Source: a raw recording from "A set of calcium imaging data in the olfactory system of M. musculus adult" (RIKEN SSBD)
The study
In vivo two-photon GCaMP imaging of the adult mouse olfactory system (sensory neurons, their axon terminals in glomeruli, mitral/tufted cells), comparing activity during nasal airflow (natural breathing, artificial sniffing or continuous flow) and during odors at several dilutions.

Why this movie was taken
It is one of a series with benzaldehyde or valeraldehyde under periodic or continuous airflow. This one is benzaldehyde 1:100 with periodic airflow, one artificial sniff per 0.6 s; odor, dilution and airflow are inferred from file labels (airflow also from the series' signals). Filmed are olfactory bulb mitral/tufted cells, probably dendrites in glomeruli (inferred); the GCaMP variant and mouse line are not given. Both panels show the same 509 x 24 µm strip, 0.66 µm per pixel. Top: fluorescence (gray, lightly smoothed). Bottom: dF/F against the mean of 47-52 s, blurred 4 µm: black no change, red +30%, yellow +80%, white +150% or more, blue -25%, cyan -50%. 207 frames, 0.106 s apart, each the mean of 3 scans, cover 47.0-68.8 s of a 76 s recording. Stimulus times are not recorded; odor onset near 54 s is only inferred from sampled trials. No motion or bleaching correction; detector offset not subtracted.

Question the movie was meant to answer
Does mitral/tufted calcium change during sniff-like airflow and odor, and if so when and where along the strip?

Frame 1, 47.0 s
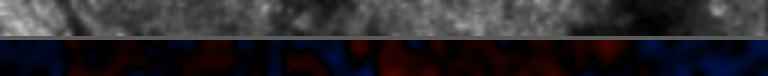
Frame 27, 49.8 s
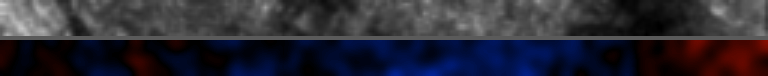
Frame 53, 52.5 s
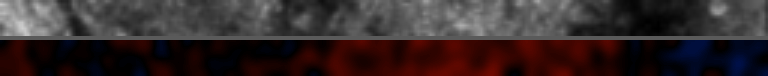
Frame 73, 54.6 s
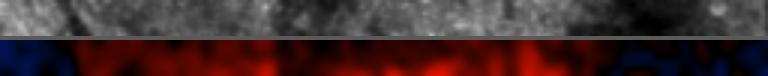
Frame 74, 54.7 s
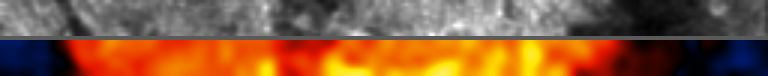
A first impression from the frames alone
Airflow coupling and odor sensitivity vary independently: a three-way dissociation along the strip. Seen: before odor, calcium swings by about ±8% per sniff in the centre and about ±6% in the bright end, but barely at all in the neighbour. During odor the neighbour rises to roughly +60–75% and becomes sniff-modulated, while the bright end gains only a brief +14%. Afterwards the neighbour loses its rhythm and the bright end keeps its own. So the centre responds to airflow and odor, the neighbour almost only to odor and the bright end almost only to airflow. Established: sensory neurons can respond to airflow, and receptors differ in ligands. Inference: airflow drive is a property of each glomerulus, not a global modulation scaled by odor responsiveness. Threshold or expression differences could contribute.

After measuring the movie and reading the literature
Air-puff rhythm and odor response rank glomeruli differently
In one strip of a mouse's smell centre, one region pulsed more with puffs of clean air than its neighbour in all four pulsed-air recordings, yet responded far less to odor; the air rhythm itself changed several-fold between recordings, so it is not a fixed label.

First, what could not be tested: sensory terminals, a calcium-insensitive channel, an airflow-off baseline and a second animal are absent, so the cause of the rhythm is inferred. The test of a fixed glomerular property, equal relative rhythms in other clean-air trials, came out against it.

When clean air is pulsed through the nose of this mouse, parts of the strip of mitral/tufted dendrites brighten and dim with each artificial sniff: 7.5% in the centre, 5.9% in the bright end and 1.3% in the neighbour between them. Benzaldehyde raises centre and neighbour alike, by about 60%, and the bright end by only 4% (peak 14%). The neighbour pulses at 10.5% during odor and is flat afterwards, while the bright end continues at 3.8%. The first reader's description is right.

The rhythm disappears before odor in 2 of 2 continuous-airflow trials, where an injected 1.3% rhythm would be seen, and in-plane motion explains almost none of it. Rhythm divided by odor response, which cancels a constant offset, separates the three regions without overlap between sub-regions. Bright end and neighbour reverse order between air and odor in 4 of 4 periodic trials, so a single airflow signal scaled by odor responsiveness does not fit.

The rest must be narrowed. Neighbour and centre reverse for odor in only 1 of 4 trials. The neighbour's rhythm is 17% and 34% of the centre's in the benzaldehyde trials but 74% and 50% in the valeraldehyde trials, before any odor. In offset-free units it goes 4.0, 2.6, 17.3, 17.3, the centre 31, 14, 28, 27. 'Almost only to odor' thus fits 2 of 4 trials. Nor is the bright end purely airflow-driven: its mean falls by 5-10% during odor in 4 of 6 movies. Adaptation, residual odor, baseline calcium or a tonic airflow response could each reshape the rhythm.

Averaging, blur and display scaling could not create the main contrast; the display ceiling does truncate the centre's valeraldehyde response, and the excerpt hides the earlier history that may explain the trial differences.

The source paper, probably Iwata and colleagues 2017, could not be opened. The nearest paper I opened, PMC13116878, already says that airflow amplitudes differ among glomeruli and suggest receptor-specific mechanosensitivity; another cites glomerulus-specific airflow oscillations. What remains is a same-region comparison with odor in one strip, an expected instance of a known result, plus a region-specific change between trials that is only suggestive.

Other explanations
1. One global airflow gain scaled by odor responsiveness: against, bright/neighbour reversal in 4 of 4 trials. 3%.

2. State, adaptation or residual odor sets the neighbour's weak rhythm. For: 4-7 fold larger in valeraldehyde trials; in offset-free units it falls after benzaldehyde from 4.0 to 1.1 and 2.7 to 1.0 (bright end 36 to 24, 20 to 14), and the centre rises after valeraldehyde from 28 to 93 and 27 to 95. Against: neighbour weakest of neighbour, centre and bright end in 4 of 4 trials. Likely contributes, 60%.

3. Neighbour driven tonically by air, so rhythm underestimates it. For: resting brightness 297-305 in continuous flow versus 106-194 in three periodic trials. Against: 228 in Val8. Needs an airflow-off baseline; cannot be run. 25%.

4. Movement. Against: in-plane translation explains at most 0.13 gray-%; rhythm absent in continuous flow. The linear test in the right end gave a 0.26 px shift, and axial motion or haemodynamics locked to the pulses cannot be tested without a second channel. Under 10% for bright end and centre.

5. Bleed from neighbours into the neighbour region. For: its phase 144° lies between 128° and 175°, so part of the 1.3% may be bleed. Against a large constant bleed: it falls to 0.34±0.22% while the others continue. If bleed, the neighbour's own coupling is even weaker.

6. Detector offset, expression, indicator nonlinearity. The ratio cancels offset and linear scale only; a threshold is not excluded, 20%.

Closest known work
Nearest opened: PMC13116878. Same - glomerulus-specific, airflow-driven basal activity; its discussion already states that airflow amplitudes differ between glomeruli and suggest receptor-specific mechanosensitivity. Differs - Twitch-2B basal maps, no sniff-by-sniff comparison with odor responses in the passages read. Left as new: only the direct comparison of rhythm with odor response in the same regions, and its change between trials.

PMC12506969 (opened, passages): same - cites glomerulus-specific airflow oscillations in mitral/tufted cells. Differs - behaviour and inhibitory network.

PMC7378796 (opened, passages): same - sniff-locking without odor, clearer in tufted than mitral cells. Differs - by cell type, not glomerulus and ligand.

PMC6597857 (opened, passages): same - artificial inhalation, clean-air responses in 9.5% of superficial tufted cells and suppression in some. Differs - 0.25 Hz inhalation, single cells.

Not opened: Iwata et al. 2017 Neuron (probable source); Wu et al. 2017 J Neurosci, PMC6596515 (tried, not in the open collection); Connelly et al. 2015 PNAS (known only from citation).

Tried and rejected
My first colour decoding plateaued falsely near 28-30% because full-scale red is about (230,20,0); those amplitudes were discarded and redone. About half of the centre's valeraldehyde odor pixels are at the 150% display ceiling (47-53%), so its ratio there is only an upper bound and is not used. Resting gray brightness was rejected as a measure of airflow sensitivity because display black level and trial drift are unknown. Whole-strip shift estimates in Val7 are confounded by intensity patterns and were replaced by per-region motion-explained amplitudes. Processing: averaging three scans lowers a 1.67 Hz rhythm by 5% in every region alike; the 4 µm blur cannot carry signal across 100-µm-wide regions (inference); the excerpt gives only about 11 sniffs before odor and misses 0-47 s, so earlier history is unseen.

